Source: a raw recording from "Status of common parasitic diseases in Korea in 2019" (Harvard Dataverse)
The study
The article covers common parasitic diseases in Korea, with keywords prevalence, diagnosis and therapeutics. It is not reported as an experiment on these cells, and no treatment, stimulus or control is recorded.

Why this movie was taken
It is one of two unrelated illustrative videos (the other shows Anisakis larvae) and shows live trophozoites of the flagellated protozoan Trichomonas vaginalis in culture medium. Single panel; grey is transmitted light, apparently unstained bright field, filmed by phone through the eyepiece (inferred). There is no fluorescent marker. Dark corners are the edge of the eyepiece field. The 150 consecutive frames are 0.033 s apart (30 frames/s), from 7.55 to 12.52 s of a 20.7 s recording, probably real time. Magnification, scale, strain, medium composition and temperature are unknown. The excerpt comes from the longest steadily lit stretch of a compressed colour video, cropped, converted to grey, resized to 50% and given one fixed contrast. It is not stabilised, so shifts of the whole picture or its shading come from the camera. The frame rate may not resolve single flagellar beats; this is one focal view, and the blurred objects are out of focus.

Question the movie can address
What do live trophozoites look like in culture, and how, if at all, do their position, orientation and shape change over about 5 s?

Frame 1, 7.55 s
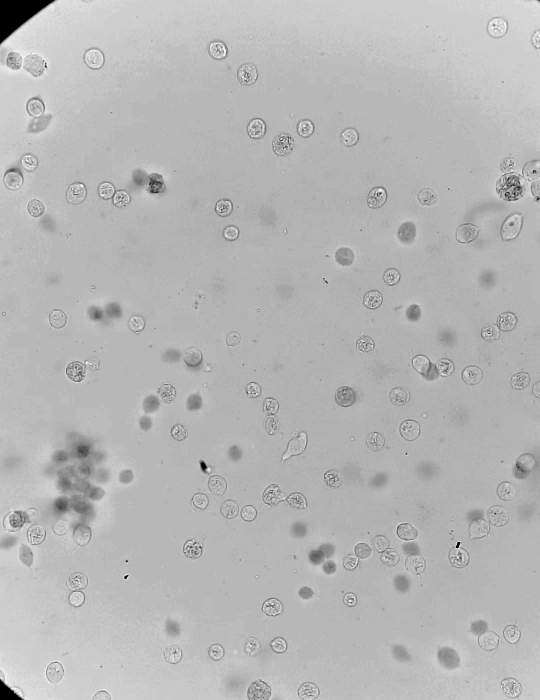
Trichomonas vaginalis is a single-celled parasite of the human urogenital tract that lives as a trophozoite and is traditionally described as having no true cyst; rounded, non-motile pseudocysts that have taken their flagella inside are also known from cultures [PMC5607515]. From other work, each trophozoite carries four free anterior flagella and a fifth bound along the body as an undulating membrane [PMC8630684]; together their beating pulls and turns the cell, usually with a jerky, rolling motion. A microtubule rod, the axostyle, runs through the body and protrudes at the rear, while hydrogenosomes make ATP without oxygen. The cell surface is pliable, so a free swimmer is pear-shaped or rounded, and an attached cell can spread and become amoeboid.

Here most in-focus cells are round to oval with granular interiors, probably a mix of hydrogenosomes, vacuoles and food material. A few are drawn out, including a teardrop-shaped cell near the centre of the field whose tapered end may be its axostyle-bearing rear. The population occupies several depths: blurred cells lie off the focal plane, and a clump, perhaps adhering cells, sits among them. Flagella are not clearly resolved, and one still cannot separate active swimmers from settled, pseudocyst-like, stressed or dead cells. No treatment is applied; the next five seconds will test which cells travel, turn or deform.

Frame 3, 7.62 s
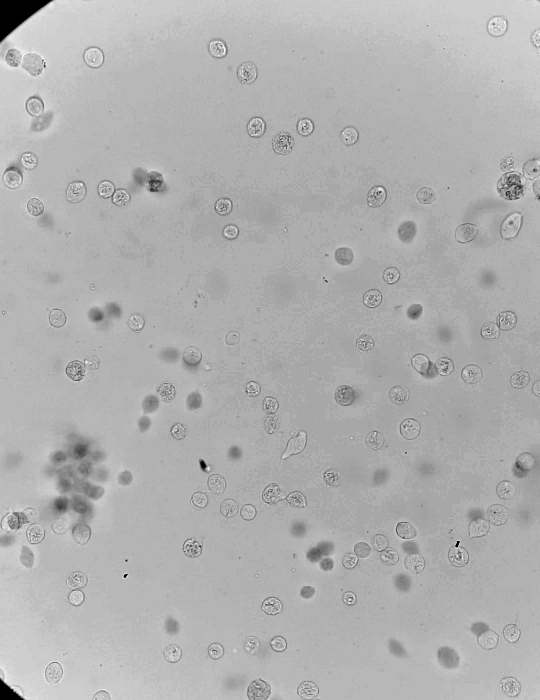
The trophozoites are already dividing into two behaviours by depth. Several out-of-focus cells, including members of the small blurred group in the lower middle of the field and isolated cells nearby, shift by a small fraction of a body length relative to their sharp neighbours. They go in different directions, so neither the slight whole-picture shift nor a uniform current explains it. These cells are probably swimming in the medium above or below the focal plane, driven by flagella that are not resolved here, although local fluid stirring remains possible over so short a time.

Most in-focus trophozoites hold their spacing and outline, probably because they have settled or are lightly attached to the glass; holding still for 0.07 s does not mean they are dead. The teardrop-shaped cell keeps its tapered shape. Two granular cells remain joined by a narrow bridge, which could be adhesion or late division.

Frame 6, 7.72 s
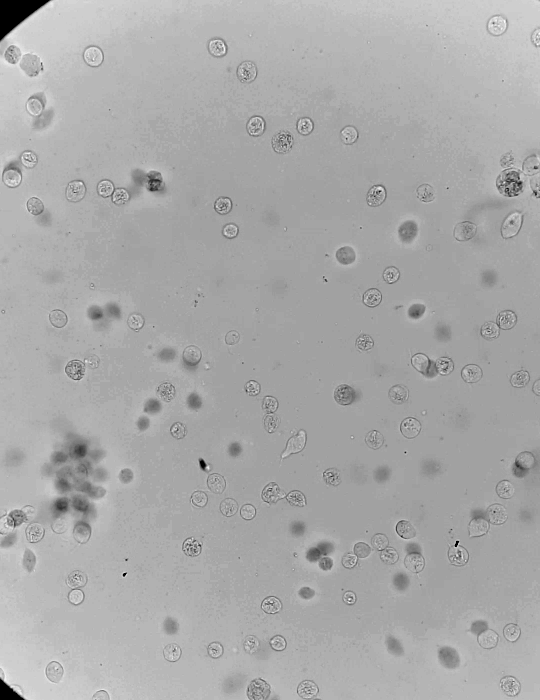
Motion continues mainly in the unattached or loosely held trophozoites. At the edge of the field beside the clump, a clear round cell slides outward and partly uncovers a darker cell that overlapped it. The spindle-shaped cell below them also moves, in a different direction, while the sharp granular neighbour stays put. These displacements are only a fraction of a body length, but they build up over successive frames, so independent flagellar propulsion is more likely than bulk flow. Near the upper rim, a blurred cell emerges from behind a focused one, again at a different depth.

One blurred cell above the clump shifts slightly and changes its projected outline, probably by rolling, though bending of its pliable surface is possible. The clump itself keeps its arrangement, which favours adhesion over chance overlap; parasite-to-parasite clumping is known from other cultures. The teardrop cell and the bridged pair do not visibly change, so the bridge remains unexplained.

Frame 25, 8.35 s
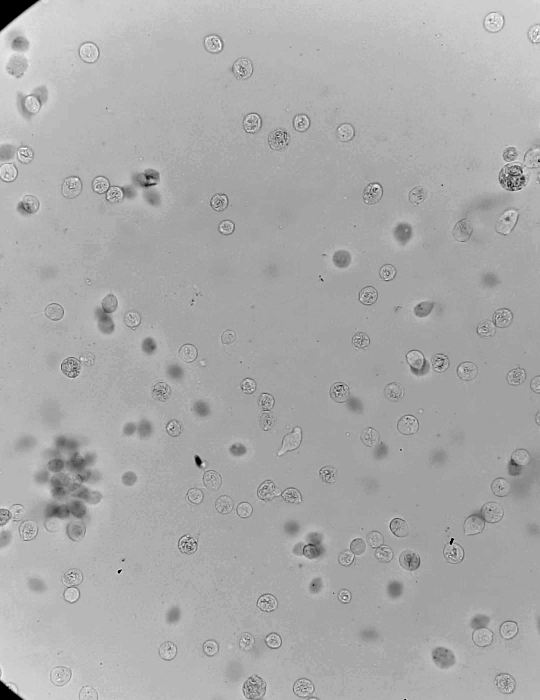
Swimming is now clear: several loose trophozoites travel about a body length or more in 0.63 s, each on its own course, while most sharp neighbours keep their spacing. The spindle-shaped cell below the clump moves away steadily and blurs as it leaves the focal plane. A blurred cell slides out from behind a sharp one above the clump, while its neighbour heads elsewhere. Such divergence rules out one shared current and fits flagellar propulsion, though no flagella are resolved on these swimmers.

Nearby, two side-by-side dark cells slide across each other: the sharper one passes over its partner and comes out on the far side, higher up, while a third, deeper cell that was barely visible beneath them comes into focus. They therefore swim past one another at different depths. Several dark cells become more pointed in outline, through rolling or true deformation.

Some clump members shift and sharpen, but the clump does not disperse, as expected if they beat while stuck together. The teardrop cell and bridged pair stay put; that bridge shows no clear sign of pulling apart. Focal depth is not a strict divide: one clear cell near the lower rim also moves.

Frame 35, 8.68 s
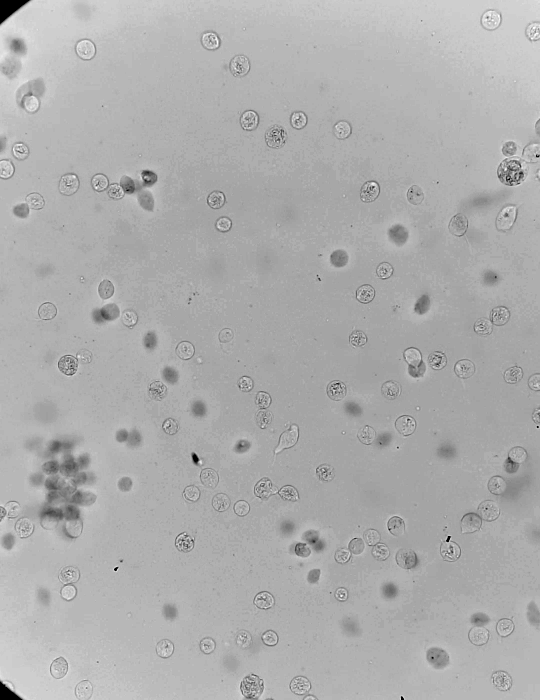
Loose trophozoites are now turning and shifting against one another more than travelling far. The pointed dark cell in the right half of the field pivots nearly in place, its long axis swinging from roughly horizontal to steep, as expected if asymmetric beating of the anterior flagella and undulating membrane turns the cell. A focused cell beside the large spindle-shaped cell near the right rim now stands upright and bears a fine thread nearly a body length long. The thread is probably a flagellum, so some sharp, stationary cells are likely to be beating too. Near the left rim, a focused trophozoite and the dark cell behind it move apart. Above the clump, the sharper upper cell pulls away by about half a body length, while the two blurred cells beneath it swing side by side and one sharpens. Higher still, a group of three comes into clearer focus, so these cells are probably changing depth.

The clump shifts slightly but keeps its arrangement, and the bridge between the granular pair persists. Several blurred cells, including a close pair beside the clump, share a small drift, so my earlier dismissal of current was too strong: weak flow may add to swimming, though it cannot explain the turning and opposed movements.

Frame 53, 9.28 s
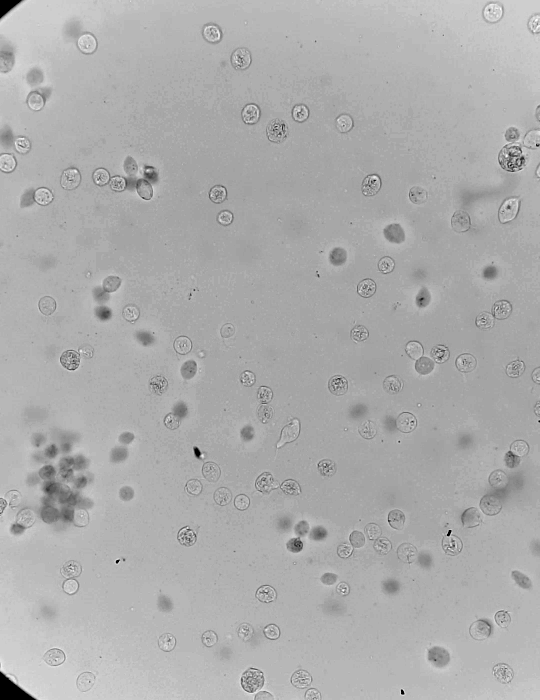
The loosely held trophozoites keep swimming and turning, and two of them now give the best evidence so far against a shared current. In the gap between the clump and the field's centre, one blurred cell moves about a body length one way and sharpens into a pointed oval, while the cell just below it moves the opposite way and partly passes behind a still, focused neighbour. Flow could not easily carry close cells in opposite directions, so flagella are probably driving them.

The close pair beside the clump turns steadily from side by side to stacked, then beyond, while staying in contact. The two may be stuck together and spun by uneven flagellar beating, or circling closely; incomplete division is another possibility.

The clump is less fixed than I suggested: its members now shift, bunch and sharpen without dispersing, so its adhesions probably allow cells to slip or roll. The teardrop cell and bridged pair remain unchanged.

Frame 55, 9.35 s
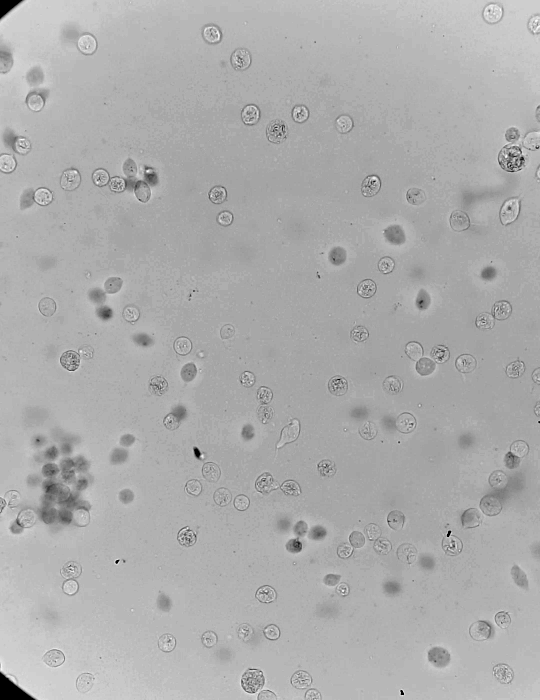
Over only 0.07 s the loose trophozoites keep turning and jostling by fractions of a body length, which fits the quick, jerky motion expected from flagellar beating better than a steady glide. In the trio above the clump, the sharper upper cell edges one way while the blurred cell just beneath it slides the other, opening their overlap, so a shared drift cannot explain both.

Near the right rim below the centre, an elongated blurred trophozoite swings its long axis to a steeper angle and shows a more tapered end. In the lower middle, another blurred cell lengthens slightly and becomes pointed. Both are probably rolling to present their pear-shaped profile, although bending of the soft surface remains possible.

Several clump members become more distinct while neighbouring settled cells stay equally sharp, suggesting that the clump's cells shift in depth while still adhering. The close pair beside it stays together with little further turning, and the teardrop cell and bridged pair are unchanged.

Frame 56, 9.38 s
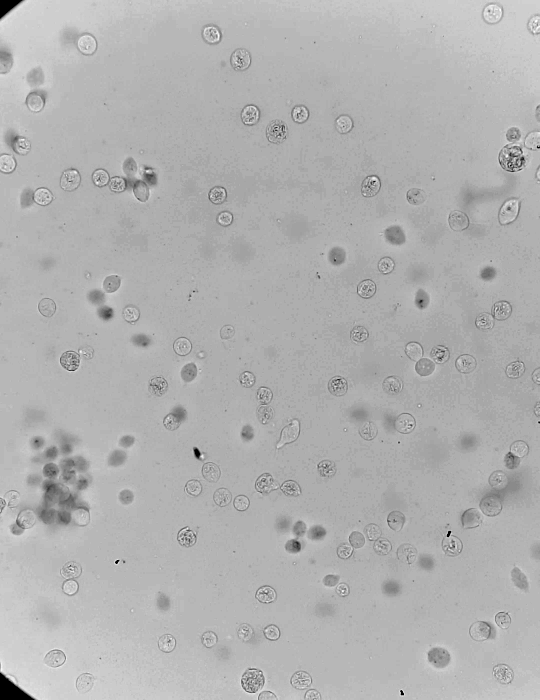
In a single frame interval (0.033 s) the trophozoites make only tiny movements, too brief to show a new direction of travel. In the trio above the clump, the sharper upper cell edges further from the two beneath it and its oval outline tips more upright. That continues its earlier separation and probably reflects rolling or turning as its unresolved flagella beat. Near the right rim, the elongated tapered cell also shifts slightly, though the change is too small to separate rolling from bending.

The settled cells around the centre keep their positions and granular contents, so whatever holds them resists movement on this timescale; this does not show whether their flagella are beating. The teardrop cell keeps its narrow tail, consistent with an axostyle-supported rear end. The granular pair still meets at a tapered point, with no visible stretching or release, so adhesion and late division remain equally open.

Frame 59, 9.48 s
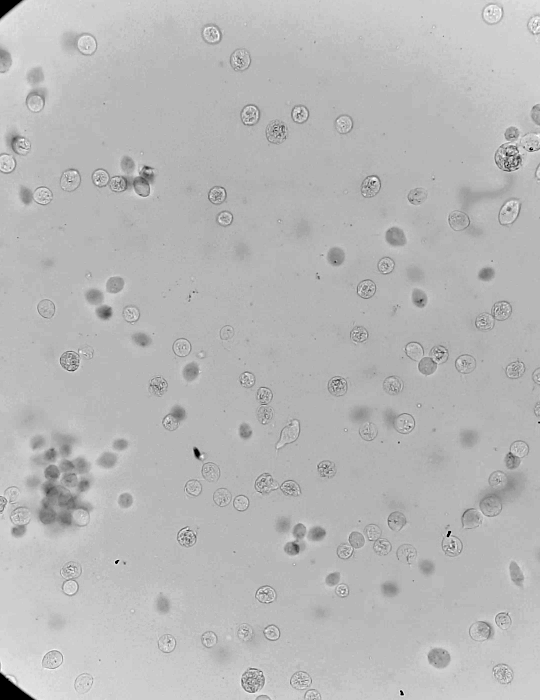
Trophozoites around the clump resume small, independent shifts within 0.1 s. The close pair slides toward the clump by under half a body length, both cells keeping their contact and nearly their orientation, so it is now travelling more than spinning. A lone blurred cell just below heads a different way, which argues against simple drift carrying both and fits flagellar propulsion, perhaps with the pair stuck together. At the clump's outer edge, a clear granular cell slides off the darker one beneath it, exposing more of it; these neighbours are probably only loosely held, if at all.

In the trio above, the upper cell keeps separating, but its oval outline becomes rounder, reversing its recent lengthening; rolling explains this more easily than lasting deformation. Near the lower right rim, the elongated cell narrows and stands steeper, probably also turning to a new profile. The teardrop cell and bridged pair remain unchanged.

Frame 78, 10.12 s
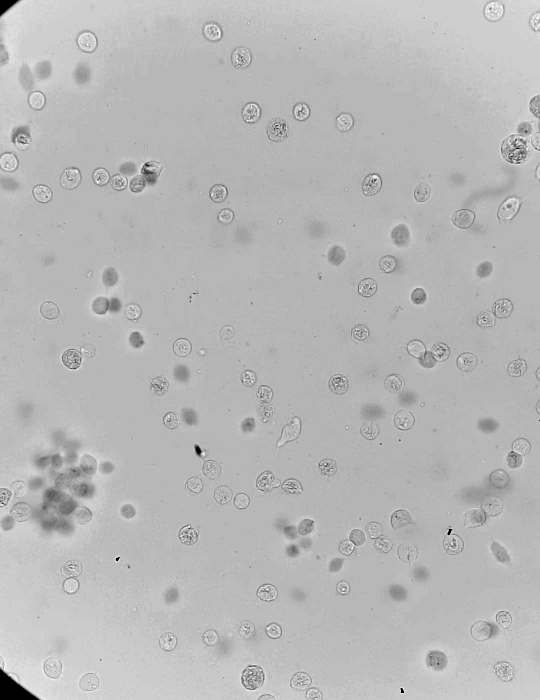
The loose trophozoites make their longest runs in several notes, and one now reaches the clump. The close pair keeps advancing; its larger member moves about a body length, sharpens and overlaps the clump's edge. Midway it is pear-shaped with its pointed end trailing, as expected if anterior flagella pull and the axostyle-bearing rear follows, and then it looks rounder, probably through rolling or contact. The smaller partner stays close behind. The lone cell below slips over half a body length on a different heading, the same one along which the clump itself is edging, so weak flow or sinking may act on both; the pair's sideways approach still fits active swimming better. Whether it adheres is not yet known.

Near the lower right rim, the slender cell travels just over a body length and tilts strongly, blunt end first, with a fine projection at its trailing tip that is probably the axostyle. Near the upper left rim, a blurred cell slips past a still, focused one and runs about two body lengths, well clear of it. The trio's lower two swing side by side.

Clump members keep rearranging without dispersing; the teardrop cell and the bridged pair's contact persist.

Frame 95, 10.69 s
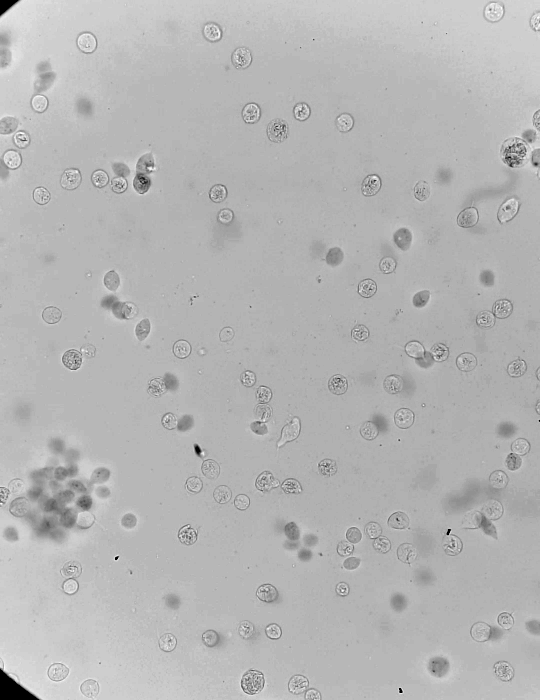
The flagellates keep manoeuvring, and the pair that reached the clump is not captured. Its larger member swings through a narrow pear-shaped profile, then lies elongated and angled outward from the clump's edge, while its partner circles from beside it to below. I read that approach too readily as arrival: any contact was brief or weak, as if the cells tumble along the edge.

Above the clump, the trio's lower two slide fully over each other and reappear at a new angle, one now overlapping a still, focused cell. They therefore pass at different depths. The nearby lone cell sharpens into a spindle, probably by rolling.

Near the lower right rim, the slender cell rights itself, then travels about one and a half body lengths to two focused cells, finishing with its narrow end trailing. This fits flagella pulling from the front, though none are resolved. Near the upper left rim, the loose cell already clear of its still neighbour runs on about one and a half body lengths more.

The clump stays together as its members shift; the teardrop cell and bridged pair are unchanged.

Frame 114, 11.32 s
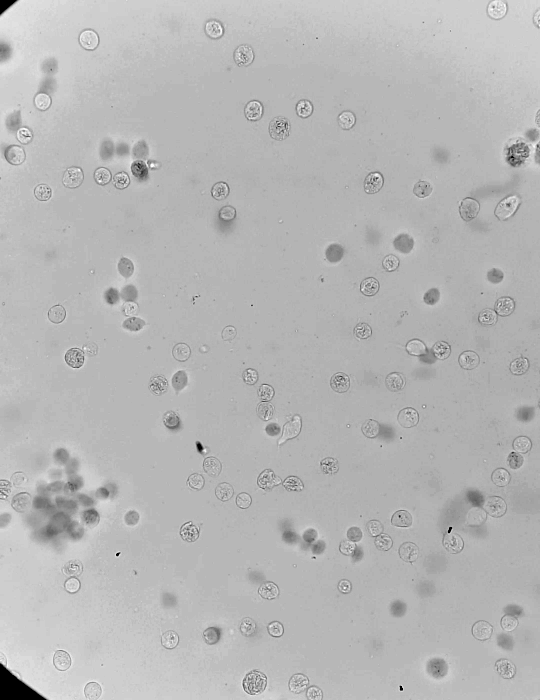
The trophozoites alternate runs with turns in place. The longest run is by a lone blurred cell inside the upper left rim: it travels more than two body lengths, speeding up, and draws level with two other cells, one emerging from behind a still, focused neighbour and the other from behind a dark, sharp one. They approach by different routes, so swimming explains this better than shared flow, and nothing shows that they adhere.

Above the clump, the spindle-shaped cell pivots from steep to nearly horizontal, probably through uneven flagellar beating, while the trio's lower two slide off a still cell. Between there and the clump, a blurred cell sharpens into a pear with a narrow tip, probably axostyle-bearing, and another slips behind its focused neighbour.

The clump itself now slips by more than half a body length toward the settled pair below, while the lone cell beside it stays put, so a current shared by both does not explain this step. At its edge, the pair's larger member turns compact, as if end-on, then both overlap but remain; they may be loosely held. Near the lower right rim, the slender cell stands upright as it crosses one of the focused cells, then blurs beyond it. The teardrop cell and bridged pair are unchanged.

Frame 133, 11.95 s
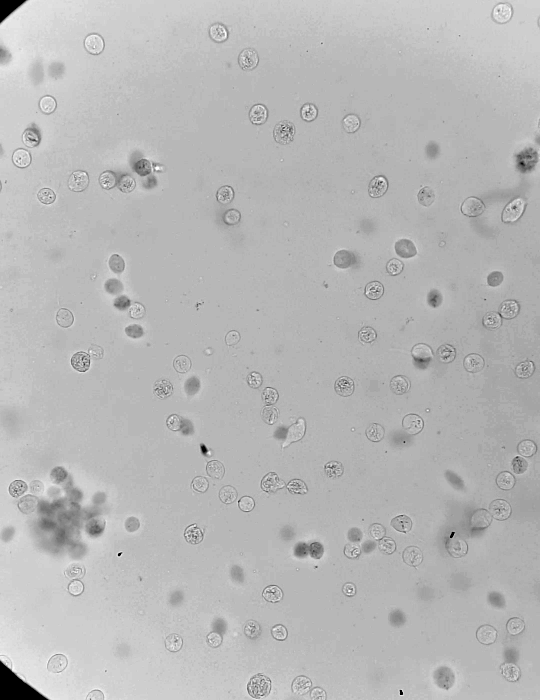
The loose trophozoites keep threading past settled neighbours at other depths, and the three cells that had drawn level near the upper left rim now part. Two advance side by side about a body length and slip behind the focused row below, while the third stays back, sliding only sideways behind a dark, sharp cell. This supports swimming without lasting adhesion, although local flow could have helped the two that moved together.

Above the clump, the trio's lower two swing quickly from side by side into a column beneath the third, probably turning around each other, while the spindle-shaped cell looks shorter, as rolling would produce. Nearer the clump, the pear-shaped cell loses its visible tip and blurs, probably through tilting or leaving focus. Toward the lower right rim, the slender cell leaves its two focused neighbours, travelling over a body length with its narrow profile.

The clump slips on by nearly half a body length. At its edge, the pair line up, separate and blur without clearly leaving, still consistent with weak holding. Another cell slides behind the unchanged teardrop cell; the bridged pair persists.

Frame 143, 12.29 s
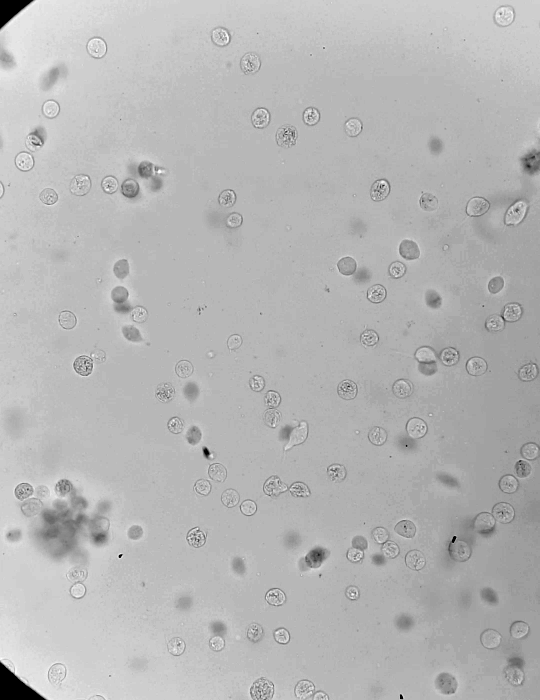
Over 0.34 s the loose trophozoites mainly turn and slide over one another at different depths. In the lower middle of the field, two dark cells that lay side by side overlap almost at once. One then sharpens into a granular, tapered shape while its blurred partner stays partly beneath it. Because they never merge, they are probably passing or rolling around each other, though brief adhesion is possible.

To their right, a blurred spindle-shaped cell, the slender swimmer from the lower right rim, swings from a diagonal to a flatter lie, by about 20 degrees, while moving less than half a body length, as uneven flagellar beating would produce. Above the clump, the trio's lower two overlap again, its upper cell becomes pointed, and the spindle-shaped neighbour shows a fine tip, which could be axostyle or flagellum. Toward the centre, a cell slides out from behind a still, focused one and sharpens, so it is probably approaching the focal plane.

Clump members shift without dispersing. The teardrop cell and bridged pair hold their shapes, so that bridge remains unexplained.

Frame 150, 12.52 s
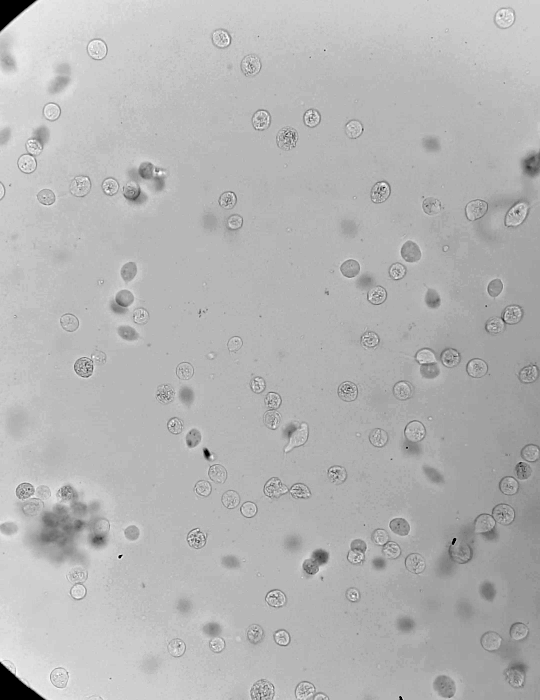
The loose trophozoites keep turning and changing depth to the end of the excerpt. In the lower middle, the overlapping pair slides apart: the lower cell emerges sharp and granular while its partner stays dark and blurred, both more rounded. The tapered shape I described as one cell was therefore probably partly their overlap; these cells are passing or rolling, with no lasting adhesion shown.

To their right, the spindle-shaped cell turns its recent pivot into travel, moving most of a body length as its long axis steepens again. Another blurred cell, left of the pair, swings from steep to nearly horizontal. Uneven flagellar beating would explain both.

Above the clump, the trio's lower two again shift over each other while its upper cell edges sideways. The clump, the teardrop cell and the bridged pair hold together. Over five seconds, rolling and focus explain most apparent shape changes; true amoeboid deformation remains unproven, as does the bridge's origin.

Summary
Trichomonas vaginalis* trophozoites are known to swim with four anterior flagella and an undulating membrane, around a stiff axostyle. Here the population behaves in two ways. Most sharply focused, granular cells keep their spacing throughout, probably settled, lightly attached or pseudocyst-like; a few slip by up to about a body length. Loose, mostly blurred cells run, pivot and change depth. Neighbours already move in different directions by 7.62 s and travel a body length or more by 8.35 s. Two close cells move in opposite directions at 9.28 s, and one cell runs over two body lengths by 11.32 s. A slender cell that appears near the lower right rim by 9.28 s ends about seven settled-cell diameters away by 12.52 s, its fine tip trailing when visible. These patterns favour flagellar propulsion, perhaps with weak flow. A pair reaches the clump at 10.12 s and stays at its edge, weakly held at most. The clump's members rearrange and, between 7.55 and 12.52 s, the whole mass shifts toward the settled pair below it and looks more compact. The bridged pair stays joined.

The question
The movie answers partly. Live trophozoites look round, oval, pear- or spindle-shaped, with granular interiors (7.55 s). Position and orientation change clearly in loose cells: the 7.55, 8.68, 9.38, 11.32 and 12.52 s frames show displacement, pivoting and focus changes beside still neighbours. Shape is less certain, because rolling, overlap and defocus can change an outline. The teardrop cell keeps the same head, flank and tail throughout; a cell behind it only makes it look broader at the end. Fine threads, probably flagella, show on a few focused cells, but beat cycles, attachment, viability and absolute speed are not resolved, and no amoeboid spreading is demonstrated.

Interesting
First, the clump moves nearly three cell diameters relative to settled cells while holding together. A lone neighbour drifts the same way by a similar distance, mostly before 10.69 s, so flow or sinking probably contributes; the clump then continues while that neighbour nearly stops, so beating members may also drag it. In other cultures, clusters float and their attachments are fragile [PMC10747464]. I am sure of the shift, unsure of the cause. Tracking with passive beads and reversible flagellar inhibition would test it.

Second, one focused cell, beside the large spindle-shaped cell near the rim, turns nearly in place at first: lying flat at 7.55 s, upright at 8.68 s with a fine thread, rounder at 9.38 s. By 12.52 s it has moved most of a body length, so any tether is loose or released; the thread, seen in different places at 8.02 and 8.68 s, is more likely a flagellum. Confidence is high for turning, low for tethering. High-speed phase contrast with tubulin labelling of similar cells would help.

Third, a few granular cells are clearly larger than their neighbours, and one lifts out of focus by 12.52 s. They could be failed divisions, heavily fed or dying cells, or tight aggregates. The size difference is clear, its meaning a guess; nuclear staining, viability dye and longer imaging would distinguish these.

